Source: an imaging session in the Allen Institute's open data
# In deep visual cortex, each of six displays had its own team of cells, even a blank screen

About half a millimetre below the surface of one mouse's visual cortex, a change of stimulus shifted the average activity of the excitatory neurons only modestly. Mainly it changed which of them were active. One set worked during drifting stripes, another during photographs, another during a film. When the screen went blank, yet another set switched on, provided the mouse was running. Cutting across these divisions, some cells tracked where the eye was pointing, even with nothing on the screen to look at.

The mouse ran for 57% of the hour, stopped and started dozens of times, and moved its eyes often. That restlessness makes the session a good place to see how this tissue combines the scene with the state of the body.

## The tissue and the experiment

Primary visual cortex receives the retina's signals through the thalamus. The cells described here lay 434 to 514 micrometres deep, which probably places them in layer 5. From other work, this is a main output layer. Its pyramidal neurons collect input from the layers above and send the result to other cortical areas and to structures that guide movement.

The mouse was a 16-week-old female from the Allen Institute's V1 Deep Dive project. Her excitatory neurons made GCaMP6s, a protein that brightens for a second or so after a cell fires. She was head-fixed on a wheel and had no task. Six planes were each imaged six times a second. Many cells appeared in more than one plane, so the 535 cell outlines amounted to about 319 neurons.

She saw six kinds of display: drifting stripes (gratings) filling the screen, the same gratings in a 30-degree patch, sparse black and white squares on grey, rapidly flashed photographs, a film, and five minutes of blank screen. Every kind but the blank came in two separate blocks. The first photograph block used 12 pictures and the second 118.

The standard visual properties were present. The film drove repeatable activity in 71% of cells. Forty-one percent distinguished among full-screen gratings and 26% among patch gratings. Thirteen percent had a receptive field, a spot on the screen where a square reliably excited them, and these fields clustered around the location of the patch.

Activity is given below in SD, the standard deviation of each cell's own signal over the hour. Unless a change is being described, zero is the cell's typical level.

## Each kind of scene recruits its own team

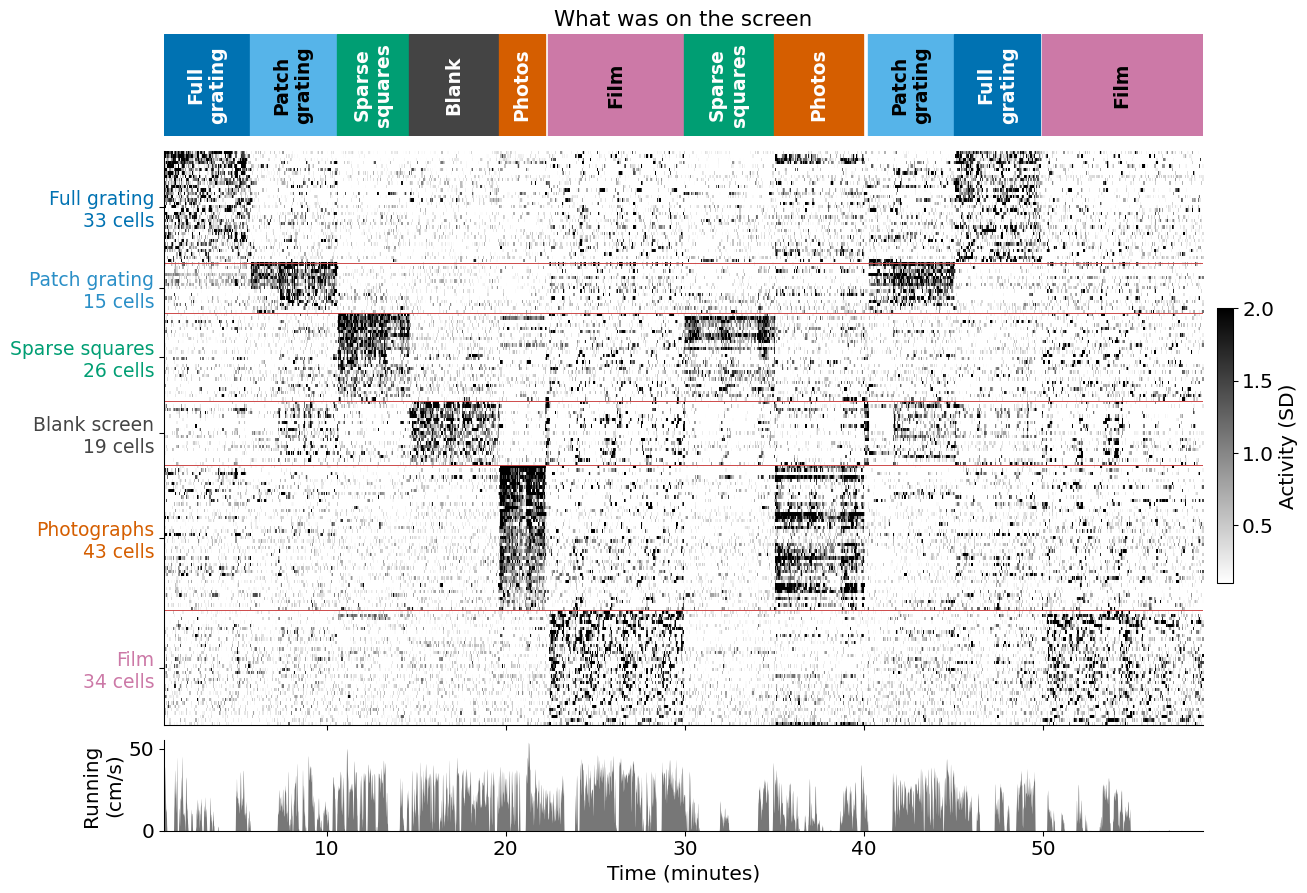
Each row in the figure is a neuron, and dark means active. On the first showing, 170 cells (53%) clearly favoured one kind of display, by at least 0.25 SD over the runner-up. They formed six groups, here called teams, of 15 to 43 cells. The rows are sorted by that first showing alone, so the later blocks are a fair test.

The teams came back. When a kind of display returned 15 to 44 minutes later, or in the second half of the blank, 74% of team members kept their favourite. Among all 319 cells, 63% did, against 18% by chance. Each team sat 0.4 to 0.9 SD above its typical level during its own stimulus and averaged about zero during the others. One second of population activity identified the kind of display with 97% accuracy. The mean of the whole population during running differed by 0.17 SD between the most and least effective displays. That is small beside the swings of the teams, though larger than the average effect of running itself, 0.12 SD.

Differences in running did not create the teams, since 62% of cells kept their favourite when only running periods were compared. Nor did the teams occupy separate territories. Their members were intermingled across the tissue and showed no clear sorting by depth.

The teams are best read as the ends of graded preferences, not as six cell types. Nearly half the cells had no clear favourite, and members of every team fired at moments in the film. The likely mechanism is ordinary selectivity for size, speed and contrast, sharpened by shared inhibition. Inhibitory cells were not recorded, so that last part is a guess. One consequence is measured, however: a single kind of stimulus gives a skewed sample of these neurons. Sixteen of the 26 cells in the sparse-square team had a mappable receptive field, yet only three distinguished among full-screen gratings.

## Some cells need a small grating, and more prefer a large one

Two of the teams were split by size alone. On the second showing, the 15 cells of the patch team rose by 0.57 SD to the patch and by 0.01 SD to the full-screen grating, averaged over directions. The large grating contains the small one, so the extra stripes must cancel the response. This is surround suppression, which other work attributes partly to somatostatin interneurons that pool activity over a wide area (Adesnik and colleagues, 2012). Running has been reported to weaken it (Ayaz and colleagues, 2013), but in these cells it stayed almost complete during running, at 0.64 against 0.04 SD. They were the extreme cases. About two in three of all the cells tuned to patch gratings were also tuned to full-screen ones, and about a third responded more to the larger size.

A larger population leaned the opposite way from the patch team. The 132 cells tuned to full-screen gratings gave only 28% as much response when their best grating shrank to the patch. Some probably sum input over a wide area. Others may simply have had receptive fields that the patch missed, although keeping the eye near its usual position restored little of the response.

The 97 most strongly driven cells reached half their peak a median of 0.44 seconds after a full-screen grating appeared, with the middle 80% spread from 0.28 to 0.78 seconds. For the same gratings, early cells tended to be early again 44 minutes later (rank correlation about 0.5), and depth did not predict the order. But a cell's timing for its best grating said little about its timing for the next best (about 0.1). The stripes drifted at one cycle per second, so part of the spread probably reflects when a stripe reached each receptive field, rather than a fixed sequence in the circuit.

## Some cells prefer an empty screen, provided the mouse runs

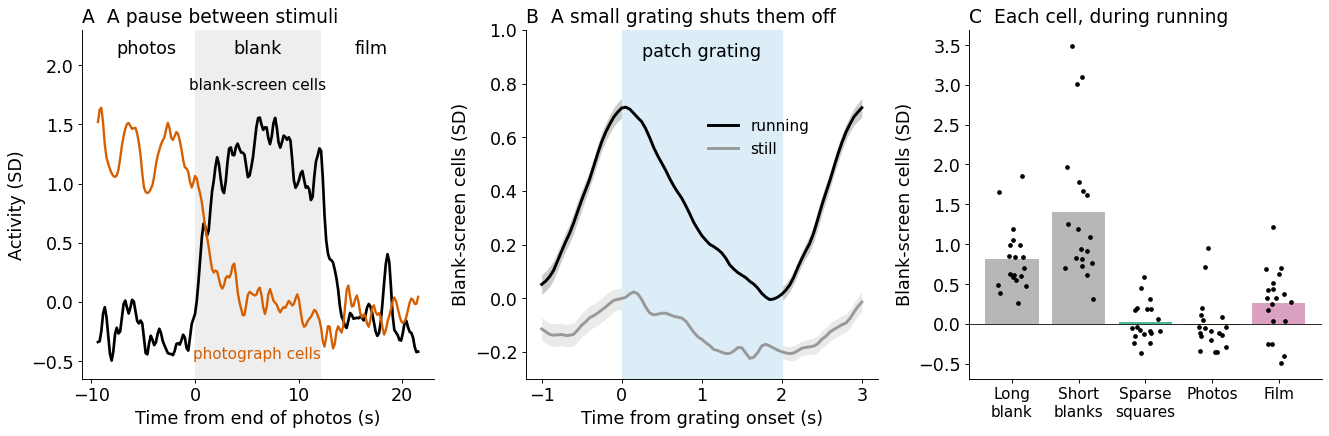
Nineteen cells, 6% of the population, preferred the blank screen. During running they averaged 0.82 SD in the second half of the long blank. That screen seems to have been brighter than the usual grey, but brightness was not the cause. In two ordinary grey pauses between blocks, lasting 12 and 15 seconds, the same cells reached 1.4 SD, and 18 of the 19 took part. Panel A shows them taking over from the photograph team and dropping out when the film begins.

Very little pattern was needed to shut them off. The sparse squares covered only 5% of the screen at a time, yet they held these cells at 0.03 SD. A patch grating brought them from 0.70 SD to zero, with half the fall complete in 0.8 seconds (panel B). They recovered halfway within about 0.5 seconds of its removal. Because the indicator fades slowly, firing probably stopped faster than this. The film silenced them less completely (panel C). During running they repeatedly came on in the same fifth of it, reaching about 0.8 SD, perhaps when their part of the picture was plain.

An empty screen alone was not enough. In the grey gaps between patch gratings, the cells reached 0.70 SD when the mouse ran and stayed at zero when she was still. During the long blank they fell to 0.22 SD in the 21 seconds she spent still. These neurons therefore seem to signal a conjunction: the animal is active, and there is little pattern in their part of the view.

Suppression extended beyond this team. Averaged over directions, full-screen gratings lowered activity in 26 cells (8%), eight of them team members. In 25 of the 26 the fall was visible in the cell's uncorrected fluorescence, so it was not a by-product of removing the glow of surrounding tissue. Five were more active in the one-second gaps between gratings than during the long blank, which suggests a rebound from inhibition.

Only about 2% of all cells were clearly suppressed and fell for every direction. That agrees with Millman and colleagues (2020), who found such across-the-board suppression by high-contrast gratings to be common in VIP interneurons, an inhibitory class, and rare in pyramidal cells. A plausible circuit for the blank-screen cells is that running supplies a steady excitatory drive, and most patterns recruit enough inhibition to cancel it. The cells might instead inherit the property from contrast-suppressed cells earlier in the visual pathway.

## Running favours the cells that are already driven

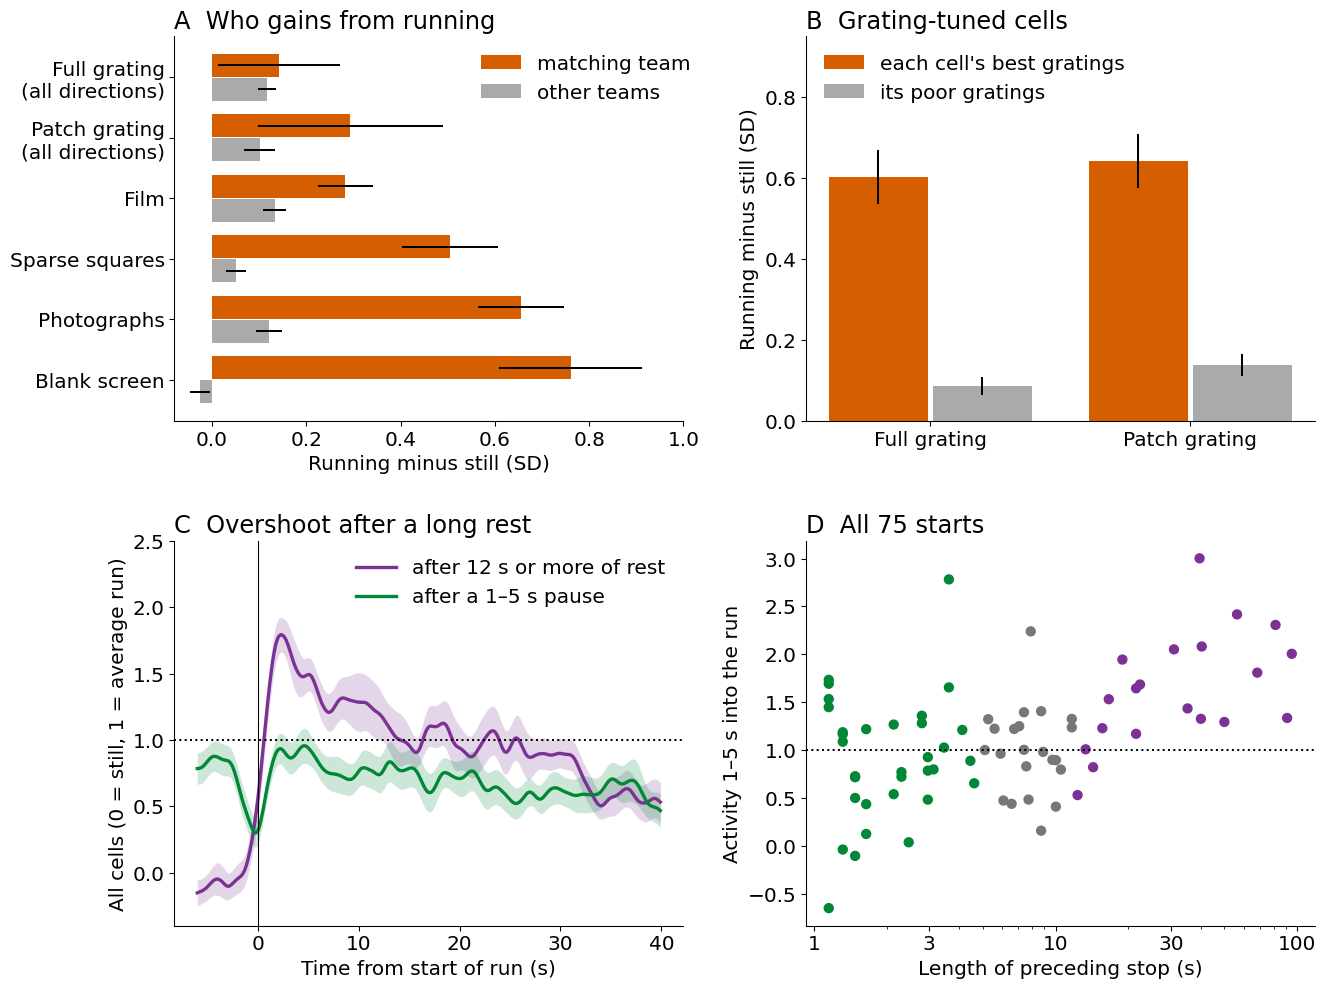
For the same stimulus, running raised activity in 165 cells (52%) and lowered it in 24 (8%). The size of the gain depended on what was on the screen (panel A). During photographs, running added 0.66 SD to the photograph team and 0.12 SD to the other teams. During sparse squares the figures were 0.51 and 0.05, and during the film 0.28 and 0.13. On the blank screen they were 0.76 and about zero, though that comparison rests on only ten seconds of stillness.

Gratings followed the same rule, one grating at a time. Averaged over all directions, the two grating teams gained little more than the others, because a tuned cell responds to only some directions. Among cells tuned to full-screen gratings, running added 0.60 SD during each cell's best gratings and 0.09 SD during its poor ones (panel B). For patch gratings the figures were 0.64 and 0.14.

Running thus acted like an amplifier applied to whichever cells were being driven. A cell that looks strongly tied to running under one stimulus can look indifferent under another. This agrees with work in the upper layers, where running boosts excitatory cells during visual stimulation but barely affects them in darkness (Pakan and colleagues, 2016). One simple mechanism would be a widespread push that matters most to cells already near their firing threshold.

Eye position did not explain the population's gain, which was as large with the eye near its usual position. Movement of the brain is also an unlikely cause, because the gain passed from team to team with the stimulus. Running and arousal could not be fully separated, since the pupil widened when the mouse ran.

## The boost depends on how long the mouse has rested

The same running speed did not always produce the same activity. Take the average difference between running and stillness as one unit. After a pause of one to five seconds, the population rose to 0.9 units early in the next run. After a rest of 12 seconds or more, it rose to 1.6 (panel C; 33 and 20 starts). Across all 75 starts, longer stops were followed by larger responses (panel D; rank correlation 0.43), although below about 12 seconds the length made no clear difference. The relation survived allowance for speed, pupil size, eye position and stimulus block.

The excess wore off over about half a minute. Counting only moments of running, the population stood at 1.6 units in the first five seconds after a long rest, 1.4 between 5 and 20 seconds, and 1.1 between 20 and 40 seconds. Beyond 80 seconds it was down to 0.8. Speed did not fall over this span, staying at about 20 to 23 centimetres per second. The early excess appeared in 18 of the 19 bouts that could be compared.

These cells thus respond to becoming active as well as to being active. Reimer and colleagues (2016) found that noradrenaline-releasing axons in cortex are most active around the start of walking and then fade, while acetylcholine-releasing axons stay active throughout. A fading signal added to a steady one would give the shape seen here. So would cells or synapses that recover during rest and tire with use. This session cannot choose between the two.

## Some cells track the direction of gaze

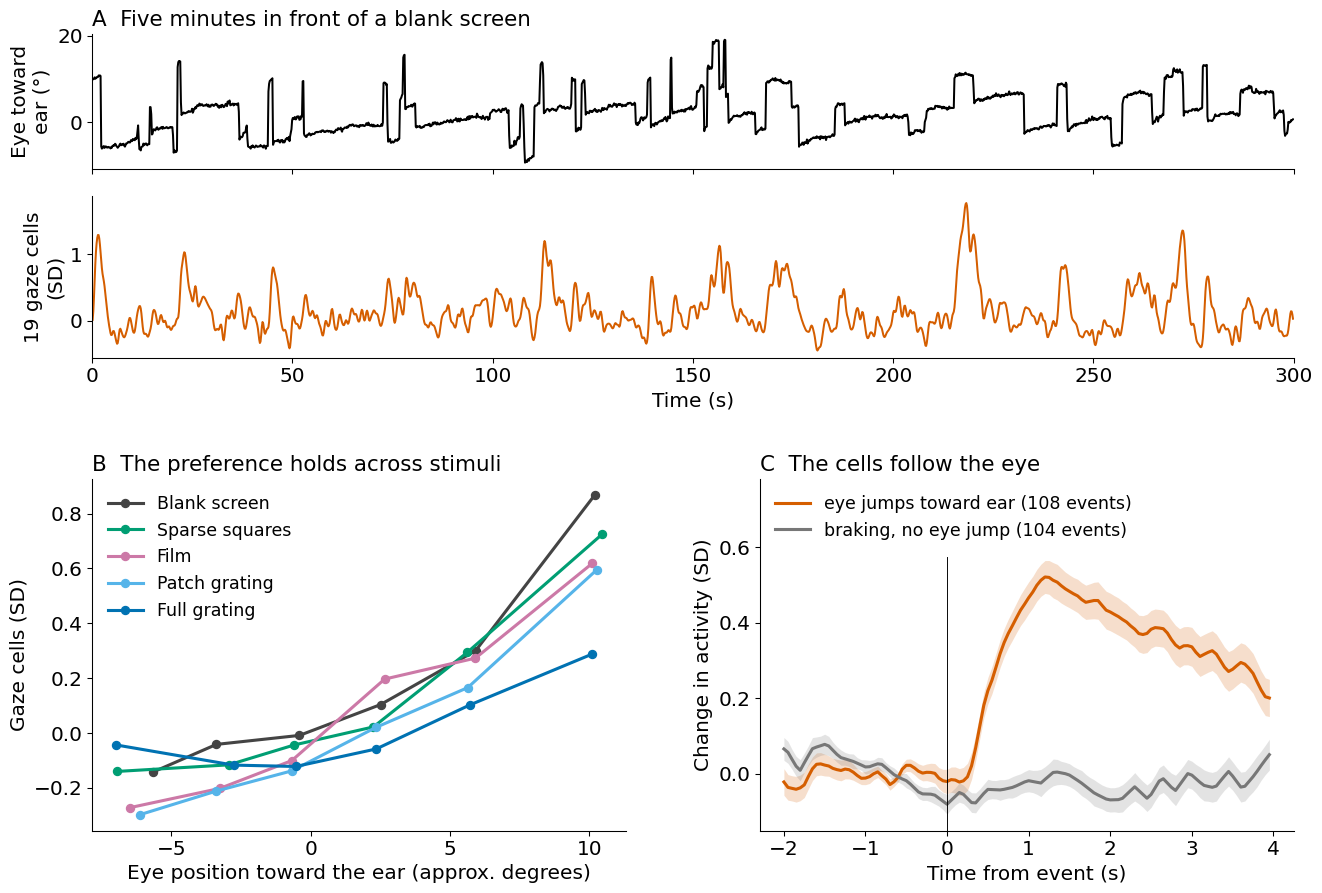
The eye made 360 large, quick sideways jumps, typically of about 8 degrees. They came 8.8 times a minute during running and about once a minute during stillness. In 65 cells (20%), activity depended on eye position after allowing for running, braking and pupil size, where fewer than one such cell would be expected by chance. Thirty-seven preferred the eye turned toward the ear and 28 toward the nose.

Some of this is unsurprising, because moving the eye changes what falls on a receptive field. The surprise is that the strongest preferences survived on a blank screen. Nineteen cells with a strong earward preference during the visual stimuli were followed into the blank period. They are a different group from the blank-screen team, with only two cells in common. Seventeen kept their preference, and their combined activity followed eye position with a correlation of 0.65 (panel A). They averaged 0.81 SD when the eye was more than about 7 degrees earward, and zero when it was central or noseward. Eight of nine strongly noseward cells also kept their preference.

The earward cells reported position and not just the jump. When the eye stayed turned for more than five seconds, they were about as active near the fifth second as in the second. They faded during longer holds, when the mouse was usually still. Their preference held under every display, although full-screen gratings roughly halved it (panel B). So did photographs, which are not plotted and during which the eye was seldom turned far.

The source is unresolved. The cells could receive a signal from the eye muscles, from the circuits that hold the eye in place, or from a neck straining to turn with it. They could also be seeing something fixed, such as the edge of the screen or part of the apparatus, that slides into view as the eye turns. Either kind of source would persist across very different images. In favour of a visual one, the signal began late and was weakened by strong patterns. Eye movements in darkness would test this, and the session had no usable ones.

## The cells mostly follow actions rather than lead them

Eye and legs moved together in this mouse. Of 167 earward jumps, 81% came with slowing on the wheel. Average speed fell from 17 to 3 centimetres per second, and half of that fall was over about 0.4 seconds before the eye moved. Noseward jumps mostly came with speeding up. In head-fixed mice, eye jumps are known to accompany attempted head turns (Meyer and colleagues, 2020), so these events may be parts of a whole-body turn.

The gaze cells could therefore have been braking cells, but they were not. They rose by 0.46 SD after large earward jumps and did not change when the mouse braked with the eye steady (panel C). They showed no build-up beforehand. Their signal began to climb about 0.3 seconds after the jump and was halfway up at 0.6 seconds. This differs from the brief signal that the pulvinar, a thalamic nucleus, sends to visual cortex starting before an eye jump (Miura and Scanziani, 2022), which imaging at this speed could easily miss.

The start of running was less clear-cut. In the last second before the first twitch of the wheel after a long rest, the population rose by only 0.02 SD, which was within chance. In the last second before the run proper, when the mouse had sometimes begun to fidget and her pupil was widening, it was up by 0.05 SD, with a rise in 15 of 20 starts. The surrounding mesh of axons and dendrites had also brightened by then. The population rose by about 0.19 SD once the run was under way. Most of the change thus came with or after the movement, and the small early part may reflect rising arousal.

## What this adds up to

In this one patch of one mouse, the scene chose which deep cortical cells were active, running and recent rest scaled how strongly they responded, and eye position shifted the activity of a minority. A structure reading their output could tell which of these displays was present and would also learn something about the animal's state. The blank screen was one more condition with its own responsive cells, so it was not a neutral baseline for this circuit. Whether the teams project to different targets, and whether they persist from day to day, remains unknown.

